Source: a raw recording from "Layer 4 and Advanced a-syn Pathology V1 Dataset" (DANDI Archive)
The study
Alpha-synuclein preformed fibrils, which seed Lewy-like aggregates, were injected into mouse primary visual cortex (V1). Neuronal calcium was imaged in vivo in layer 4 (Scnn1a-Cre:GCaMP8s mice, 3-6 months after injection) and in advanced pathology (Thy1-jRGECO1a mice, 11-13 months).

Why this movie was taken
It is one of many recordings, not selected for its content, made to follow V1 activity. It is a visual stimulation run labelled DG (read as drifting gratings) in a live Scnn1a-Cre:GCaMP8s mouse, 4 months after injection. Whether this mouse got fibrils or was a control is not stated. GCaMP8s, mainly in layer 4 excitatory neurons, brightens when they fire; it does not label aggregates. Left: two-photon fluorescence. Right: same field, dF/F against each pixel's 30th percentile in this clip, 0% (black) to +63% (white); speckle is noise, embossed edges are tissue motion. The clip is raw frames 60-659 of 1500 at 10 Hz, 4 averaged per frame (0.4 s), 0-59.6 s; brief events are blurred. Frames were rigidly aligned and smoothed; bleaching was not corrected. Stimulus times and spatial scale are not recorded; orientation may be rotated or mirrored.

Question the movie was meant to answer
Which cells or regions change in fluorescence during the visual stimulation run, when, and are any changes isolated or shared across the field?

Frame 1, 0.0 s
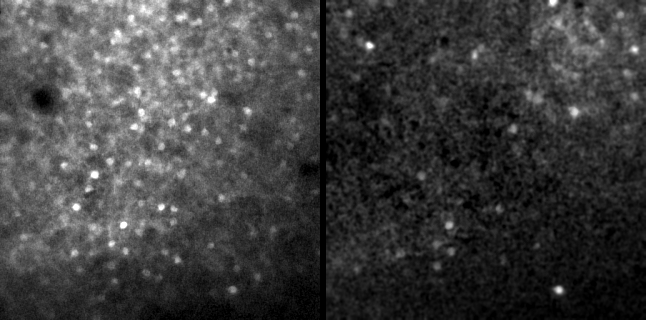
Layer 4 excitatory neurons in this mouse's primary visual cortex carry GCaMP8s, which brightens when spikes let calcium into the cell. The small bright spots are probably their cell bodies. The haze between them is neuropil, the mesh of dendrites and axons whose summed calcium signal reflects local population activity. The round dark gap is probably a blood vessel, which holds no sensor.

In mouse V1 generally, layer 4 is a main target of visual thalamic input, and recurrent excitation and inhibition shape its output. Many cells there prefer particular grating orientations or directions, so a drifting grating should recruit a subset. The run asks which cells respond and whether they do so alone or together. Seeded alpha-synuclein could disturb that balance, but this mouse's treatment is unknown and the sensor does not show aggregates.

At this moment activity is sparse. A handful of scattered somata stand well above their own baselines, while most cells that are bright in raw fluorescence barely register in dF/F, so their brightness probably reflects sensor level or resting calcium more than current firing. Neuropil in one corner is also modestly raised, suggesting regional activity, although its straight edge hints at a processing contribution. Whether a grating is on is unknown.

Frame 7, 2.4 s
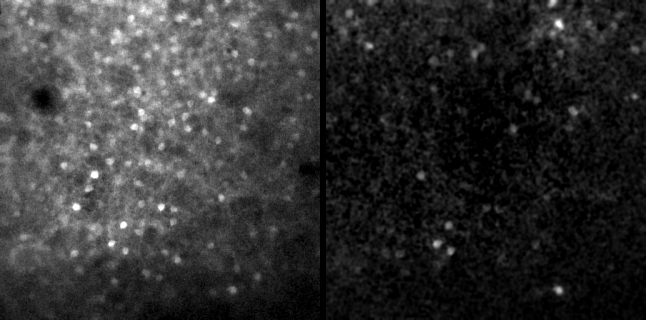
The local population is quieting, and it does so unevenly. Neuropil in the raised corner stays elevated for about a second, then sinks toward baseline by 2.0 s. A fainter rise spreads more widely at 1.2 s and also fades. The unevenness favours real local calcium activity in dendrites and axons over a uniform gain change. The dark vessel cannot decide this, because dF/F damps dim areas and the vessel's measurable rim brightens at least as much, in proportion, as the tissue around it. Tissue motion may also contribute.

Individual neurons keep their own timing. One soma in the active corner, already raised at the start, reaches the display ceiling by 0.4 s and remains bright after the surrounding haze has fallen. A mid-field cell peaks near 1.2 s, then weakens, while a neighbour in the lower cluster climbs at the same moment and partly stays up. The far lower soma dims only gradually. GCaMP8s generally decays within a second or so, so the persistent cells are probably still spiking. Waning visual drive, a behavioural state change or spontaneous activity could each explain the shared decline.

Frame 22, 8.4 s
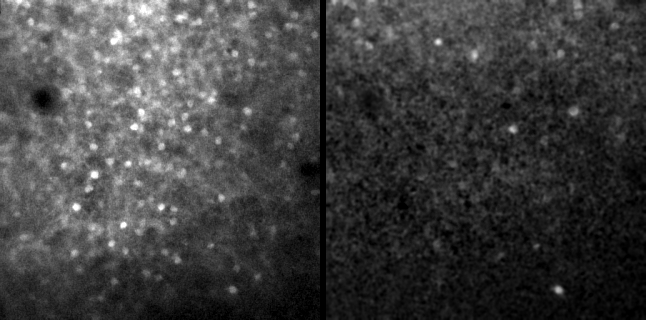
The population swings from weak shared activity to quiet and back, while the set of active neurons changes. Neuropil rises faintly around 3.2-4.4 s, sinks by 5.6-7.2 s, then rises again by 8.4 s, most strongly across the upper field. That last rise comes without a shift of the tissue and is about twice as large above as below, which supports regional calcium activity; motion complicates the 4.4 s signals.

The corner soma stays near the display ceiling until about 4.8 s, then falls over 1-2 s, as expected when spiking stops and calcium is cleared. The lower cluster fades by 8.4 s. Meanwhile an upper soma becomes strongly active from 4.8 s and peaks near 5.2-5.6 s, as the neuropil falls quiet, so its drive is at least partly its own. One mid-field cell brightens by 7.6 s, before the shared rise, while another peaks with it at 8.4 s. The far lower soma also recovers after weakening, so its earlier dimming was not a one-way decay. Successive gratings recruiting differently tuned cells could produce this turnover; so could spontaneous firing or changing arousal.

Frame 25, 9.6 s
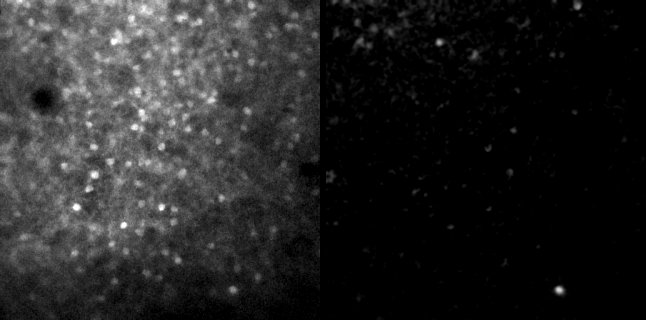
The shared rise recedes while a few neurons continue firing. Neuropil weakens through 8.8-9.2 s, then falls abruptly across nearly the whole field by 9.6 s, with only patches of the upper field still raised. The fading of common synaptic drive, or inhibition that follows it, could explain the gradual part. The last step is about a tenth of the field's brightness within 0.4 s. The tissue does not jump sideways then, and the resting cells lose only about 3% of their contrast, so the haze itself has fallen more than a simple loss of brightness would predict; a small focal change remains possible.

The two mid-field cells active at 8.4 s also drop out, but in sequence: one is already weak by 8.8 s, while its neighbour holds on and fades over 9.2-9.6 s. The far lower soma instead brightens by 8.8 s and stays high, the upper soma remains active, and a cell at the upper edge strengthens. Their persistence through the field-wide fall supports cell-specific spiking, whether tuned or spontaneous.

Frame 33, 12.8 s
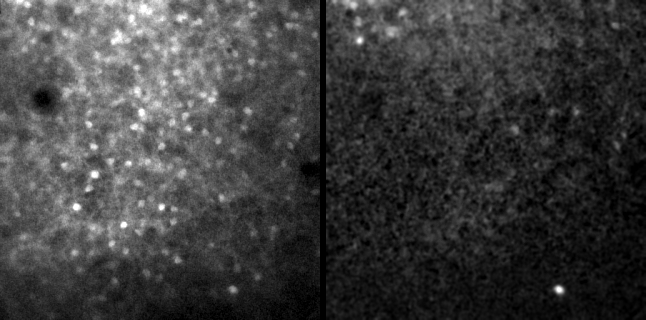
The population stays quiet for about two seconds, then returns to shared activity. Neuropil sits slightly below baseline from 9.6 to 11.2 s while the upper soma fades and the far lower soma weakens. A faint rise, strongest in the upper field, appears at 11.6 s and spreads across most of the field by 12.8 s. The tissue stays in register through this onset, and the rise builds over more than a second from the upper field, which favours renewed synaptic activity over displacement, although a focal or brightness change cannot be excluded.

Individual neurons rejoin at different times. An upper-left soma, faint at 10.8 s, climbs from 11.2 s, jumps at 11.6 s and stays bright. The far lower soma recovers by 12.4 s, and further upper-left cells brighten by 12.8 s, whereas a mid-field soma glows weakly throughout. Common visual drive or arousal could underlie the shared rise, with tuning or local inhibition staggering the cells.

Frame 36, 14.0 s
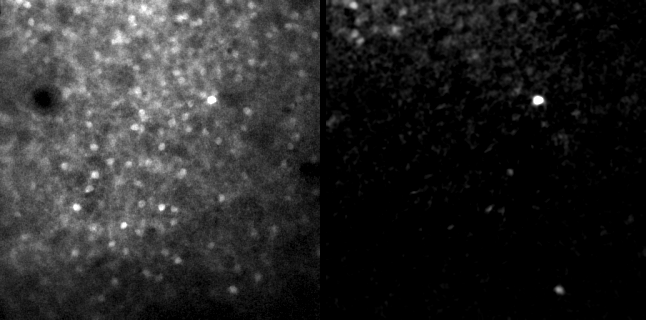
The shared rise peaks and collapses, and one neuron fires strongly as it falls. Neuropil brightens across most of the field at 13.2 s, then drops at 13.6 s, and by 14.0 s only the upper field is still raised. Waning synaptic drive or recruited inhibition could end such an episode, but motion-like relief at 13.2 s means displacement may exaggerate both the peak and the fall.

A mid-field soma, unremarkable at 13.2 s, jumps to the top of the dF/F range by 13.6 s and holds there at 14.0 s. It brightens in place while its neighbours do not, so a spike burst is much likelier than a focal shift. A faint patch beside it at 13.6 s, possibly its dendrites or nearby active neuropil, fades sooner.

Meanwhile the upper-left soma that had jumped at 11.6 s weakens, other cells there stay raised, and the far lower soma dims by 14.0 s. Tuned input or spontaneous bursting could explain this handover.

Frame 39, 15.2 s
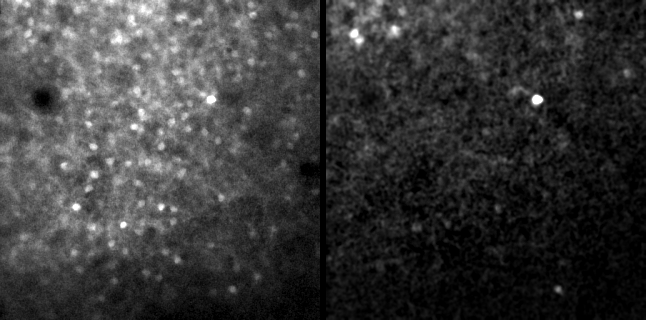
The population falls silent and then re-engages, while several neurons fire on their own schedule. Neuropil sinks well below baseline across nearly the whole field at 14.4 s, returns faintly in the upper field by 14.8 s and spreads field-wide by 15.2 s. The tissue stays in register, and the upper field leads as at 11.6 s, which favours renewed shared synaptic activity, with stronger drive or denser sensor there.

The mid-field soma stays at the top of the dF/F range throughout, now over 1.6 s, so it is probably still spiking; any slow decline is hidden by the display ceiling. The faint patch beside it is visible again by 15.2 s, so its earlier fading was not final.

A tight upper-left pair and a nearby cell strengthen from 14.4-14.8 s, before the broad rise is complete, suggesting local or tuned drive. Two cells toward the opposite side join only at 15.2 s, while the far lower soma remains weak.

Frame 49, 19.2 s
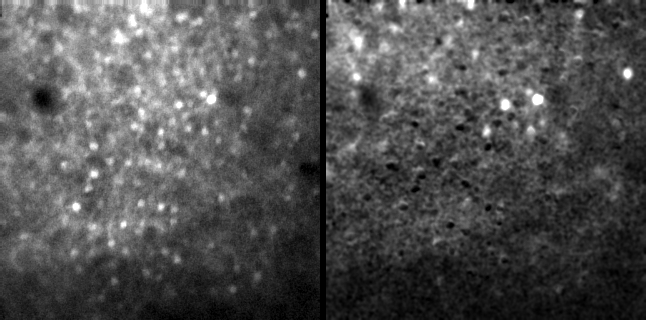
The population passes active firing from cell to cell, quiets, then re-engages in its strongest shared episode yet, though not all of that rise is secure. Neuropil stays modestly raised to 17.2 s while a left-side soma switches on by 16.4 s and two mid-field cells by 16.8-17.2 s. The upper-left pair fades meanwhile, consistent with changing tuned input or spontaneous turnover. By 18.4 s neuropil is near baseline, most completely in the lower field, yet the left-side soma still glows, so its drive is at least partly its own.

By 19.2 s neuropil is about a fifth above baseline across the field, most in the upper part near the vessel. The brain also starts to move sideways from about 16 s, so the animal has probably moved, and arousal or locomotion could add to the drive. However, many resting somata dim or turn dark in dF/F, so an axial shift probably contributes. A neighbour of the persistent mid-field soma and a cell at the opposite side become very bright, probably by spiking, though refocusing may add. The mid-field soma dips slightly at 18.4 s, but the whole field loses contrast then, so this need not mean its firing paused.

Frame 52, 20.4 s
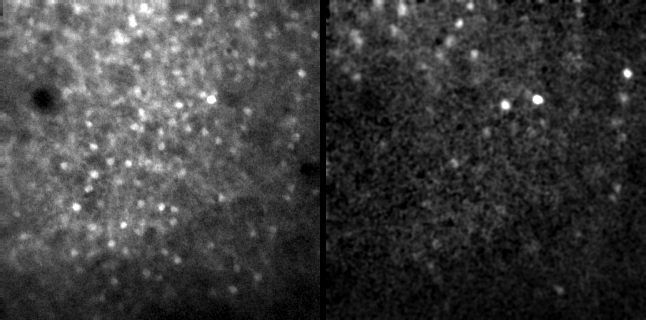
The shared episode subsides in steps without ending, and three neurons keep firing through it. Neuropil falls sharply by 19.6 s, rises a little at 20.0 s, and by 20.4 s still lies about a tenth above baseline, half its 19.2 s level, with the upper field and the side away from the vessel highest. Most somata that had gone dark return to baseline with the first fall, so displacement probably inflated the 19.2 s peak. Relief at 20.0 s makes that small rebound doubtful too.

The mid-field soma, its neighbour and the cell at the opposite side stay near the top of the dF/F range as focus recovers, so spiking now explains them much better than refocusing. The left-side soma instead fades by 20.4 s, as does a weaker mid-field cell. Two upper-field cells strengthen by 19.6 s and stay raised, and a central cell lights at 20.0 s, then dims. Tuned input to a few cells, or their own spontaneous firing, could sustain activity while common drive wanes.

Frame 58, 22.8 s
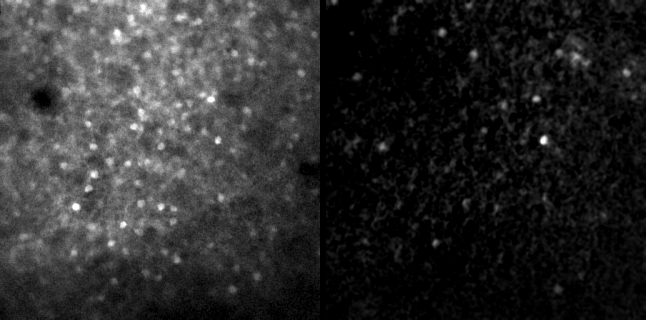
The three long-firing neurons lose their drive in turn while a different cell takes over. One of the mid-field pair weakens from 21.6 s, the opposite-side soma drops at 22.0 s, and the pair's other member sags only slightly until 22.4 s before falling by half at 22.8 s. Their staggered but overlapping declines fit falling calcium after spiking slows, perhaps because a shared input ended. A soma just below the pair, only modestly raised at 21.6 s, jumps to the top of the dF/F range by 22.0 s and is still bright at 22.8 s, so it is probably bursting. A change of grating could produce this handover, as could spontaneous turnover.

The central cell fires more clearly at 20.8-21.2 s, then fades by 22.4 s. The far lower soma peaks around 21.2-21.6 s.

Neuropil, slightly raised around 21.2 s amid motion relief, sinks to near or below baseline almost everywhere by 22.8 s. A small group of cells and neuropil near the opposite-side soma instead strengthens from 22.4 s, suggesting local drive. Displacement may exaggerate the wider fall.

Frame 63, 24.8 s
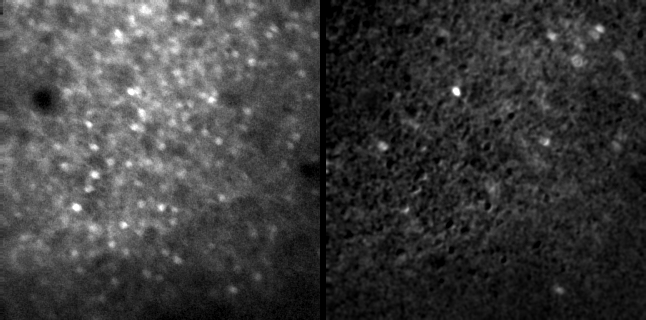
The population reaches a near-silent point, then shared activity returns and a new neuron takes the lead. Neuropil is near or below baseline almost everywhere at 23.2-23.6 s, while the bursting soma below the mid-field pair fades, as expected when spiking slows and calcium is cleared. A left-side soma brightens during this lull, so its drive does not depend on the shared rise.

Neuropil then recovers across most of the field from 24.0 s. Motion relief clouds 24.0 and 24.8 s, but the rise is also clear at 24.4 s, when relief is weak, favouring some renewed synaptic or arousal-related activity. An upper mid-field soma, indistinct at 24.0 s, switches on by 24.4 s and nears the top of the dF/F range by 24.8 s; its neighbours do not follow, so it is probably bursting. The fading soma partly rebounds by 24.4 s, then weakens, and the far lower soma peaks around the same time. Common drive may have set this timing, with tuning or spontaneous firing selecting the cells.

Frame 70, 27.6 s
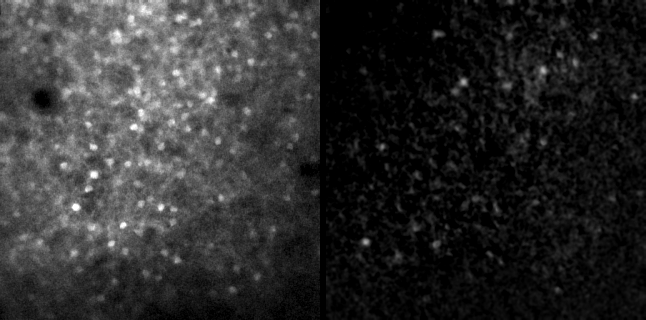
The shared episode ebbs and returns before collapsing, while firing passes between adjacent neurons. The upper mid-field soma stays near the top of the dF/F range through 25.6 s, then fades over 26.4-27.2 s, as expected when spiking slows and calcium is cleared. A cell touching it, only a faint patch at 25.6 s, is clearly active by 26.4 s and outlasts it. The two could be coupled or differently tuned; this sequence cannot separate those.

A lower-left soma switches on by 25.6 s and peaks near 26.8-27.2 s. Neuropil rises again at 26.8 s, most clearly away from the vessel side. The cells stay sharp, which supports real but regionally uneven synaptic drive, although the brain is displaced sideways then as at 25.2 s, so movement or arousal may be involved. The far lower soma and an opposite-side cell rebound with it, suggesting shared input. By 27.6 s neuropil is near or below baseline almost everywhere and most cells are weakening, yet one upper-field soma brightens, so its drive is probably local.

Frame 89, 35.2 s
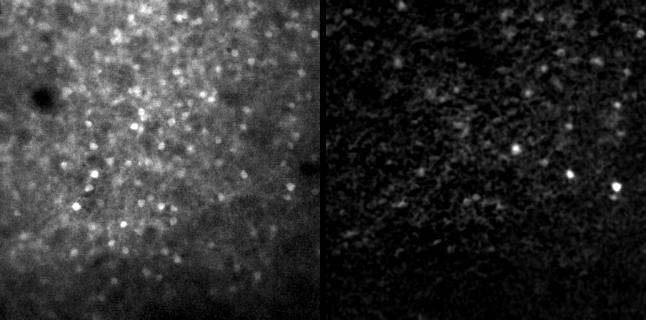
The population drops into another low, recovers, then channels strong firing through a few neurons in turn. At 29.6-30.0 s nearly the whole field lies below baseline, except for some cells and neuropil in the upper field; the fall is similar to that after 9.6 s and shallower than at 14.4 s. Waning drive probably contributes, but so uniform a fall could include a focus or brightness change.

By 31.2 s neuropil is raised broadly, strongest mid-field, with little motion relief, consistent with returning synaptic drive. A left-side soma and a mid-field soma brighten with it, then diverge: the left one nears the display ceiling by 32.8 s while the mid-field one is faint, then the mid-field one surges by 33.6-34.0 s as the left stays bright. By 35.2 s the left has nearly faded, the mid-field cell is still bright, and two opposite-side cells have switched on as neuropil falls. Their firing therefore probably reflects selective input, from grating tuning or spontaneous local activity, although relief at 34.0-35.2 s makes the neuropil changes there less secure.

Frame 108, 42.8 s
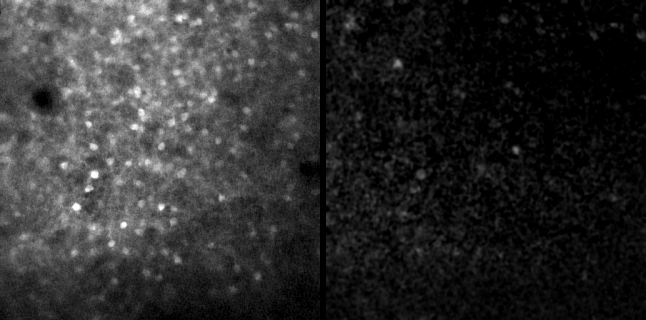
The population keeps cycling between weak shared activity and near-silence, while different neurons take turns and one mid-field neuron re-engages. Both opposite-side cells lose about half their signal by 36.4 s even as neuropil rises across much of the field, so their firing was not simply following the common drive. A soma on the vessel side, silent at 35.6 s, becomes the brightest cell at 37.2 s as neuropil falls, then loses half its signal within a second: probably a burst. A neighbour above it peaks at 38.8 s. The mid-field soma declines more slowly and is weak by 39.2 s, then surges near the top of the dF/F range at 40.0-40.4 s, implying a new burst rather than lingering calcium.

A left-side soma and a cell beside the vessel are also bright at 40.4 s, with neuropil broadly but modestly raised. Shared input may therefore have helped recruit them, with tuning or local excitability selecting which cells fired strongly.

By 41.6 s most of the field lies below baseline, and at 42.0 s it reaches its deepest low so far. Falling synaptic drive probably contributes, but a focus or brightness change could too. By 42.8 s neuropil partly recovers in the vessel-side and lower field; the mid-field soma remains weakly active and an upper-left soma brightens.

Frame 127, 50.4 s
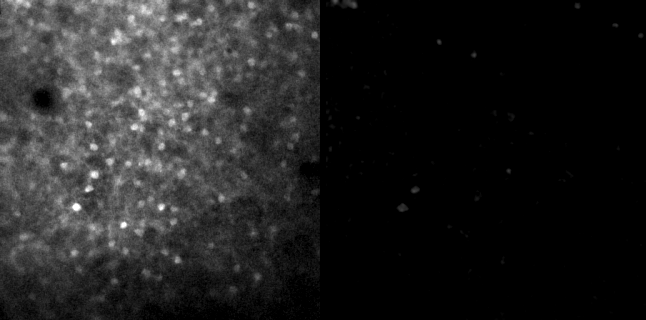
The population runs through two weak shared rises, each ending in a deep low, while two upper-field neurons outlast the shared changes. Neuropil is raised at 44.0 s, peaks at 44.8 s, is nearly all below baseline by 46.4 s, rises again at 48.0-48.4 s, most in the lower field away from the vessel, and is below baseline almost everywhere by 50.4 s. The uneven second rise favours returning synaptic drive, though focus or brightness changes could contribute to the uniform lows.

One upper soma leads at 44.0-45.2 s; its neighbour stays strong through the 46.4 s low, and both are bright at 49.2 s, so local or tuned input probably sustains them. A lower-field soma instead brightens at 44.0 s and again near 47.6-48.0 s and fades between, roughly with the shared drive. A mid-field soma, indistinct at 48.0 s, approaches the display ceiling at 49.2 s and is faint by 50.4 s: probably a brief burst. An angular left-side soma flashes in place at 48.4 s and halves within 0.4 s. It and a resting-bright neighbour are still faintly raised at 50.4 s. The angular outline is the cell's own shape, so a short burst explains the flash better than displacement, though the faint remainder could be either.

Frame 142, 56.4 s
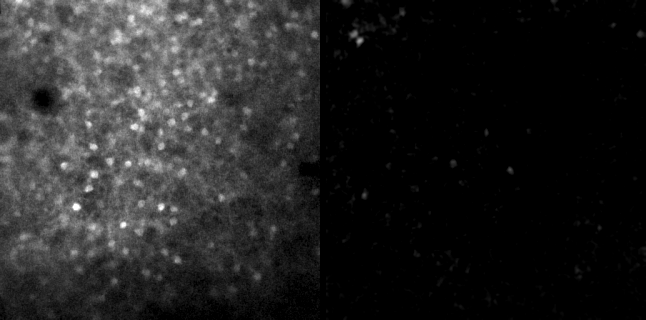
The population makes a brief, weak shared rise between deep lows, then stays near silence with a few isolated neurons active. Neuropil lifts slightly on the vessel side and in the lower field at 50.8 s, sinks well below baseline by 51.6 s, then becomes weakly raised over much of the field at 52.4 s, strongest on the vessel side. It has fallen again by 52.8-53.6 s and only partly returns at 54.4-54.8 s. The tissue stays in register through these steps. Waxing and waning synaptic drive could explain them, but focus or brightness changes remain possible, and uncorrected bleaching could deepen these late lows.

A lower-field soma brightens with the 52.0-52.4 s rise and is gone by 53.6 s, consistent with shared recruitment, although it is already faintly visible in the preceding low. A mid-field soma instead becomes active at 52.8-53.2 s as the field falls and fades to baseline by 55.6 s. Another brightens at 54.8-55.2 s and fades, while a tight upper-left pair becomes active over 55.2-56.0 s and holds to 56.4 s without a field-wide rise. Local or tuned input, or spontaneous firing, could drive these cells.

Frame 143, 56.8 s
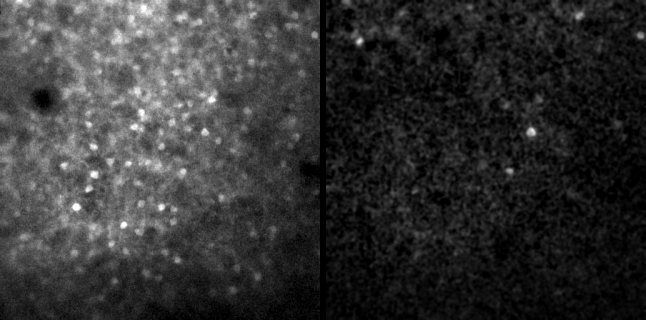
One mid-field neuron fires strongly as the near-silence lifts. It is at baseline at 56.4 s, yet within 0.4 s it is the brightest mid-field cell in dF/F and also brightens in raw fluorescence. Its rise is about four times that of the field, so a spike burst is likelier than refocusing alone. A nearby soma, weakly active before, also strengthens markedly, so the two may share input, while another sinks into its surroundings.

Toward the upper edge, one soma switches on and another strengthens. In the upper-left pair, one member brightens further while the other weakens slightly and is largely lost in the rising haze, so their amplitudes need not move together. Differently tuned input or spontaneous firing could select these cells.

Neuropil meanwhile rises from below baseline to about 5% above it across nearly the whole field. Renewed synaptic drive may contribute, but the step is abrupt and almost equal in every region, so recovered focus or brightness is at least as likely, even though the tissue does not move sideways. The preceding field-wide low was therefore probably not simply bleaching.

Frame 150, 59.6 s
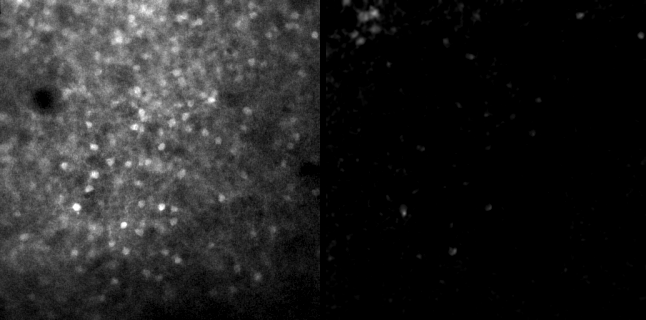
The population sinks back to near-silence by the end of the clip, while a local group in the upper-left corner re-engages. The mid-field burst holds through 57.2 s, then fades over 57.6-58.4 s, and the active soma near it is gone by 58.4 s, as expected when spiking slows and calcium is cleared. The field reaches its lowest level of the clip at 58.0 s and is still far below baseline at 58.4 s, so focus or brightness loss probably deepens the decline.

At 58.8 s neuropil partly returns, most visibly in the mid- and lower-left field, and an upper-edge soma brightens strongly before weakening by 59.6 s. A resting-bright left-side soma also lights then, together with a small spot abutting its lower side, and both stay partly raised to 59.6 s. The spot may be a proximal dendrite or nearby process, so local calcium activity and a small focal shift are both possible.

Several upper-left cells rise together by 57.6 s, fade at 58.4 s, and are active again at 59.6 s amid the wider low. Shared local input could drive them, although corner motion may contribute. Without stimulus times, tuned responses and spontaneous activity remain indistinguishable.

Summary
Layer 4 excitatory neurons in V1 receive tuned thalamic input, which recurrent excitation amplifies (PMC5199194) while inhibition helps shape which of them fire. Here GCaMP8s reports two overlapping levels of activity. Neuropil, the summed signal of dendrites and axons, waxes and wanes across much of the field: raised near 8.4, 12.8-13.2, 15.2, 19.2-20.4, 25.2-26.8, 31.2, 48.0-48.4 and, weakly, 52.4 s, and at or below baseline at 9.6-11.2, 14.4, 23.2-23.6, 30.0, 42.0, 46.4 and 58.0-58.4 s. The dark vessel does not show these swings to be calcium, because dF/F damps dim areas and the vessel's measurable rim brightens with its surroundings. Better support is that the swings are regionally uneven, and that more neurons stand out during them: about 7 of 85 tracked cells when the field is bright, about 3 when it is dim, after allowing for local brightness. Focus or brightness changes still affect some steps, and the brain moves sideways at 16-28 s.

On top of this, a changing minority of neurons fires strongly. A mid-field soma is active from 13.6 to about 22.4 s, and others burst near 22.0, 24.8, 34.0, 37.2, 40.4, 49.2 and 56.8 s. Activity thins over the minute, from about 9 clearly active cells in the first 6 s to about 3 in the last 18 s, with a dimmer field; bleaching or focus may contribute. By 59.6 s most of the field is quiet, while an upper-left group remains active. Tuned input or spontaneous firing could select these cells.

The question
The movie answers this partly. Changes are both isolated and shared. Isolated firing is the clearest: individual somata jump while most of their neighbours do not at 13.6, 22.0-22.8 and 37.2 s, and one upper-field cell stays active through the 46.4 s low. The 56.8 s burst also far exceeds the field's rise, though a nearby cell strengthens with it. Shared rises are most convincing at 8.4, 12.8, 24.4 and 31.2 s, when the tissue is in register; 26.8 s coincides with displacement, and 19.2 and 56.8 s are much less secure. Small groups also change together, as in the upper-left corner at 12.8, 57.6 and 59.6 s. Swings of similar size occur in this mouse's spontaneous run a month later, so they need no grating. Without stimulus times, the movie cannot show which changes gratings caused, nor any tuning. With treatment unknown, it says nothing about alpha-synuclein's effect.

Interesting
First, one mid-field neuron stayed active for about nine seconds. This could reflect sustained drive or repeated bursts, hidden by the display ceiling. Cells in the spontaneous run stay raised longer, so it need not mean unusual excitability. I am fairly confident in the prolonged activity, but not its cause. Full-rate traces aligned to stimuli, with targeted electrophysiology, would separate these.

Second, the number of active cells rises with the neuropil more than shuffled timing predicts, yet many bursts fall in lows. Other work found stimulus-independent neuropil activity coherent over at least 200 µm in layer 2/3 (PMC5519560). Whether particular cells follow the population more than others is unclear: a lower-field soma seemed to do so at 44-52 s, but not over the whole clip. Brain movement at 16-28 s suggests the animal moved, so arousal may add. Correlating motion-corrected, neuropil-subtracted traces across the full run, with running and pupil records, would test it.

Third, touching cells fired in sequence over 24.8-27.6 s, while an upper-left pair active together at 56.0-56.4 s changed in opposite directions by 56.8 s, only weakly in one member. Neighbours may have different tuning or inhibit one another indirectly. The first timing is moderately secure, the mechanism a guess. Repeated gratings would test tuning; single-cell optogenetic stimulation would test interaction.

